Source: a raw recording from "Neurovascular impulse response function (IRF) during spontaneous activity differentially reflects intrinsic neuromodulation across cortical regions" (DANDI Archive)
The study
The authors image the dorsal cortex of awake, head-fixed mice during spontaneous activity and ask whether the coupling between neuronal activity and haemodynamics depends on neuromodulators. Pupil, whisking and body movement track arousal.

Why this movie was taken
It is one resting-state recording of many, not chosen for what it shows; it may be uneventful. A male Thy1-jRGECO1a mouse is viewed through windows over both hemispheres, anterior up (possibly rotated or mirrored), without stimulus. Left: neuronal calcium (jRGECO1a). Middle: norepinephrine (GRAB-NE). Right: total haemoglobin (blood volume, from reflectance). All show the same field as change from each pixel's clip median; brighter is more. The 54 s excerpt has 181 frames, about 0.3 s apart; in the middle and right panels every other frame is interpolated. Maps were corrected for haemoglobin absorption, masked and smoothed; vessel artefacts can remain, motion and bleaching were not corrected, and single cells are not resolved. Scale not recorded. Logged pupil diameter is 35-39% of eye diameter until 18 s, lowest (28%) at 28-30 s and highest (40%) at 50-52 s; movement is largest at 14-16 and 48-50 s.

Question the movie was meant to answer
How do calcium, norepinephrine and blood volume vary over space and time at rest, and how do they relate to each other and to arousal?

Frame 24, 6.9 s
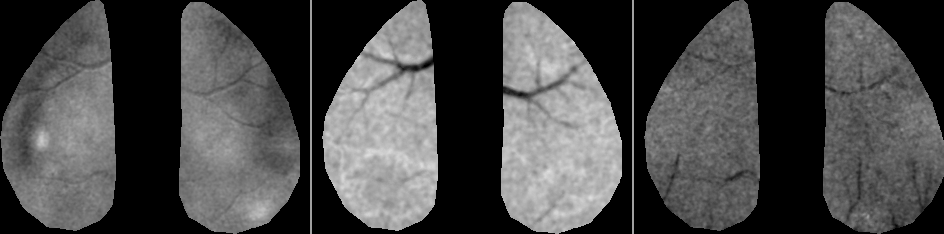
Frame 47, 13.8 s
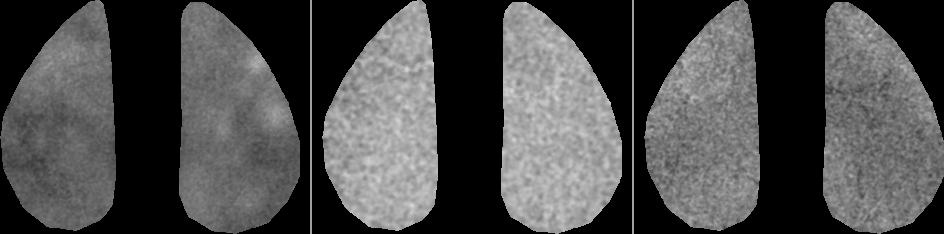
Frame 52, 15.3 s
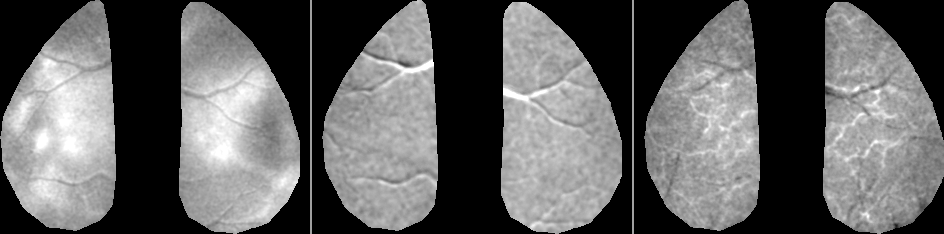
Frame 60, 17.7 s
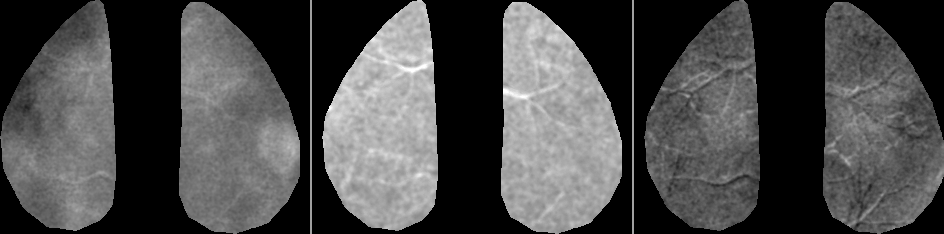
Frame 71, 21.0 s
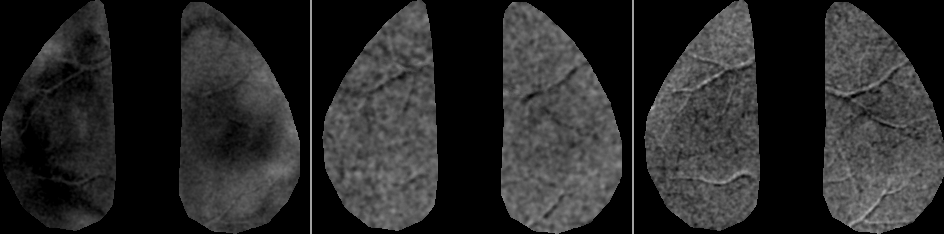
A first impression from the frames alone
Cortex-wide blood volume swings too fast for ordinary arteriolar dilation and drainage. Seen (measured in the notes): blood volume goes from about -1.4 to +1.3 uM in 1.2 s (6.6-7.8 s), from 2.0 to 0.1 uM in 0.6 s (16.8-17.4 s), and up 1.9 uM in 0.6 s (45.6-46.2 s), nearly uniformly. Known: functional dilation takes about a second or more and blood volume usually returns over seconds. Inference: a mechanical or sampled component may dominate the global signal, such as intracranial or venous pressure changes from body movement and breathing, aliased breathing or heartbeat, or an illumination change. It could account for part of the weak and inconsistent relation of blood volume to GRAB-NE, whereas local filling would remain neurovascular.

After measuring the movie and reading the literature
Fast cortex-wide blood swings are mostly vessel filling
Blood volume over the whole mouse cortex rises and falls together within about a second in all six recordings examined; the swings are small and follow the blood vessels, so they look like ordinary resting blood-volume fluctuation rather than lamp flicker or image shake, but what drives them could not be tested.

The cause of these swings could not be tested: breathing, heart rate, pressure, single wavelengths and native-rate traces are missing. What can be tested is whether the swings are real and whether they look like an artefact.

They are real. Blood volume climbs from -1.39 to +1.26 uM at 6.6-7.8 s, drops from 1.96 to 0.13 uM at 16.8-17.4 s and rises by 1.88 uM at 45.6-46.2 s. The hemispheres move together (r 0.98), and one pattern carries 91% of step variance. The behaviour recurs in 5 of 5 other movies, mutant-sensor control included.

The first reader judged this too fast for vessels and suspected pressure, aliasing or lighting. A lighting change should add the same amount everywhere. Instead, in 6 of 6 movies fine vessel structure tracks the global steps, explaining 84-87% of their variance against at most 14% for a uniform fake with the same spectrum, and it predicts steps in unseen halves in 12 of 12 tests (r 0.55-0.92). The result has limits: the vessel excess is only 8-13% in the main movie, and it is weaker for fast than slow changes in 10 of 12 halves, so some uniform or capillary addition is possible. Image shift appears as a separate, memoryless component in 4 of 6 movies, including the main one; in the mutant control motion is less securely excluded (r 0.60).

Excerpting could have produced part of it. Blood volume was taken every 0.6 s from 10 Hz maps, which folds breathing and heartbeat. Irregular breathing or heartbeat should look erratic (simulated mean lag-1 -0.36 to 0.17); the global trace is smoother in 6 of 6 (0.34-0.64). Steady breathing near 2 or 3 Hz could nearly mimic this (about +0.3), so a minor share is likely and a dominant one unlikely. Mask averaging did not create the swings, since single regions show them too, and interpolation only halves each step over two displayed frames.

Speed is not telling. Local steps with the global mean removed still reach 1.2-4.1 uM per 0.6 s, and published awake haemoglobin excursions are several times larger.

The driver stays open. Calcium predicts the global signal poorly, with p below 0.05 in 2 of 5 movies and not here. Movement relates to step size in 2 of 6 and not here. Passive pressure filling would also follow vessels.

A large global haemodynamic component in awake mice was described in 2016 (PMC4922613); only these measurements of step size and vessel structure are added. The source paper could not be read. The observation stands; the claim that it is too fast for vessels does not.

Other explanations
1. Passive filling by arterial, venous or intracranial pressure (15%): untested; would also be vessel-shaped. Step size against 2 s movement bins: main r 0.20 p 0.44; 769 -0.03 p 0.89; 724 0.29 p 0.26; 824 -0.34 p 0.07; 888 0.50 p 0.07 (largest step 0.59, p 0.04); 850 0.52 p 0.04. So 2 of 6 favour movement by one measure or the other, main does not, and the bins are coarse.
2. Aliased breathing or heartbeat as the dominant part (10%): sampling at 0.6 s folds both. Simulations with 15% breathing jitter at 2-4 Hz give mean lag-1 -0.36 to 0.10 with 21-46% of power above 0.6 Hz; heart 8-13 Hz with 5% jitter gives -0.19 to 0.17 and 20-37%. Observed in 6 of 6: 0.34-0.64 and 2-8%. Against this rejection: steady breathing near 2 or 3 Hz gives lag-1 about +0.3 with almost no power above 0.6 Hz, and pulsation is itself vessel-shaped. If folded power is flat it is at most 6-27% of variance (13% in main), so a minor share is likely.
3. Illumination or camera gain (5%): a uniform offset fails the fine-structure test in 6 of 6; a smaller uniform addition is not excluded.
4. Image motion or focus (5%): separate edge component in 4 of 6. |Step| against fine-structure change is 0.14 in main but 0.60 in the mutant control 724 and 0.36 in 850, so motion is less securely excluded there; part of the held-out fine map could include edges.

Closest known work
Nearest: PMC4922613 (opened; Pisauro 2016). Same: awake mice, green-light blood-volume imaging, typically 10 Hz; a global component synchronous over the field, not stimulus-driven, almost twice the local stimulus response, related to pupil; its spectrum caption notes a respiratory peak at about 2-3 Hz. Differs: one posterior window, single wavelength, no calcium or NE, no slew-rate test. Left as new here: only that step sizes and vessel structure were measured in six bilateral or unilateral dorsal-cortex clips; no new phenomenon.
PMC8282088 (passages; Zhang 2021): oxygen fluctuations with an extra 0.1-0.3 Hz band, matching arterial oscillations that persist with neural activity blocked; variance unchanged by silencing. Differs: point oxygen electrodes.
PMC7758068 (passages): resting and evoked HbT sizes. Differs: sleep study, small ROI.
PMC12361817 (passages): awake vasomotion strongest in arterial walls but usually unsynchronised across vessels, which does not match swings this uniform.
PMC6893036 (abstract only): locomotion oxygenation modulated by respiration. PMC7741032: not available.

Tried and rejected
Calcium-to-HbT lag: main peaks at -1.2 s (HbT leading), other movies elsewhere; not used as causal evidence.
GRAB against HbT at zero lag: -0.26 main, +0.57 in 769 (same mouse), -0.63 in 888, -0.57 in 850, -0.26 in 824, and in the mutant 724 -0.18 (-0.51 at 1.8 s). No null was run. Signs conflict, and a link with a sensor meant not to report NE warns of residual haemoglobin effects; nothing is claimed about NE.
Vessel-before-global timing: zero lag in 6 of 6; 0.6 s sampling too coarse. Arteries and veins were not told apart.
In-sample vessel excess (22%) replaced by the held-out 8-13%.

